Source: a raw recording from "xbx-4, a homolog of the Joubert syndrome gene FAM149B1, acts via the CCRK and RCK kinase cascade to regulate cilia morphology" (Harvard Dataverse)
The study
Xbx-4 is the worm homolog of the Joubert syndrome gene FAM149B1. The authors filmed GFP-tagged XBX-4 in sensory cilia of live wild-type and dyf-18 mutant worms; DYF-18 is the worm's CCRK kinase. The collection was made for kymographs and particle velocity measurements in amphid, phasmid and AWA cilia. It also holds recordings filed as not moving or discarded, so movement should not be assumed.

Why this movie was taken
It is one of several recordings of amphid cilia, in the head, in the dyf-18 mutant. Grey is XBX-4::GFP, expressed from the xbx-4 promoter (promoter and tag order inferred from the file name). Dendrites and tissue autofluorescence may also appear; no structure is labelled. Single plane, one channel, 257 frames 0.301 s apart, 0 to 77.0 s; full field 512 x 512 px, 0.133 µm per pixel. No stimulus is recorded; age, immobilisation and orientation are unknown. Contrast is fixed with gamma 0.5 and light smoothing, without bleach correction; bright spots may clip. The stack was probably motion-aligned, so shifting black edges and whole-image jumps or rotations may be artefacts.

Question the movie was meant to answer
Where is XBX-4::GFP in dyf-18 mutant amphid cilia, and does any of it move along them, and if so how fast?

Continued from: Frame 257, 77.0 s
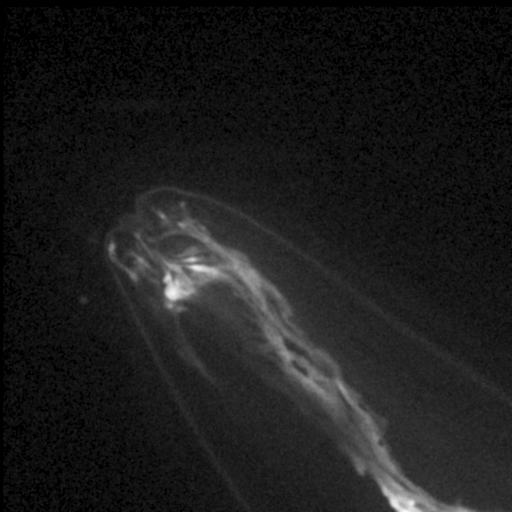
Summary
Amphid neurons make ciliary proteins in cell bodies behind this field and send dendrites to the nose. In other work, IFT motors then carry cargo along the cilia, under influence of kinases including DYF-18/CCRK, whose loss elongates cilia (PMC9391949). Here XBX-4::GFP fills a brush of short processes about 10 µm behind the nose tip, probably overlapping ciliary bases and proximal cilia. It continues into dimmer, forward-converging strands, probably cilia, and into long dendrite-like fibres behind.

From 0 to 73.7 s this pattern persisted without local build-up or trackable carriers. Brush, strands and the fibres just behind them dimmed together by about 15 to 20%, as bleaching would do. The pool could be retained or replaced as fast as it leaves. The worm supplied the visible motion: the head drew back about 1.6 µm over the first 7 to 10 s, crept forward about 2.6 µm by 30 s (near 0.35 µm/s around 15–17 s), drew back near 35–40 s, crept forward again until 52 s, then retracted through 61.7–73.7 s while flexing. From 74.0 s the focal plane shifted through the head, probably by sample displacement or refocusing. It had settled by about 75 s on other processes in the same bundle, with the brush still bright.

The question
The movie answers this partly. Location is fairly clear: at 0.0, 13.8, 37.3 and 61.7 s, XBX-4::GFP occupies the brush, the strands ahead and dendrite-like fibres. It is therefore not confined to cilia, although no marker identifies each compartment and autofluorescence may contribute. Two wild-type recordings show the same compartments, so dendritic signal is not a dyf-18 defect.

For movement, no particle could be followed along a strand, so I can give no speed. In kymographs of the strands and dendrite-like fibres, added simulated particles moving at 0.8 µm/s stood out when frequent and 10% as bright as the local signal, and faintly at 5%. Nothing that clear was present from 0 to 73.7 s; 74.0–74.6 s is unusable, and the last 2.4 s adds little. Dimmer, rarer or out-of-plane carriers remain possible. The same measurement found no clear track in either wild-type recording, so the lack of visible transport cannot be attributed to losing DYF-18.

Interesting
1. The brush stays much brighter than the strands ahead, which reach about a third of its brightness; it is also brighter at 77.0 s in another plane. The strands reach about 0.7 to 0.9 of the base in the two wild-type heads, but about 0.5 and 0.8 in two other dyf-18 heads. XBX-4 may enter these cilia less, or endings may overlap and strands leave the plane. I am confident of the contrast here, not of a mutant effect. A transition-zone or basal marker and z-stacks in more animals would separate these; FRAP would distinguish retention from exchange.

2. The forked process and the spot beneath the lip lie apart from the main strands, and the spot repeatedly lengthens into a thin process (4.8, 37.3 s). They may be endings of other ciliated neurons, such as labial or cephalic cells. Published expression is described in dye-filling amphid and phasmid neurons (PMC13126320), so wider expression would be an extension. Wild-type heads also show short bright processes beside the lips, so these are unlikely to be mutant-specific. Cell-specific markers would test it.

3. The new plane reveals gaps in the dendrite-like bundle and a rounded outline about 4 µm across. Dendrites may loop, or pass around another cell. The bundle is also spread here but compact in another dyf-18 head and in both wild types, so a mutant defect is only a guess. Z-stacks with dendrite and glial markers, in wild type and dyf-18, would decide.

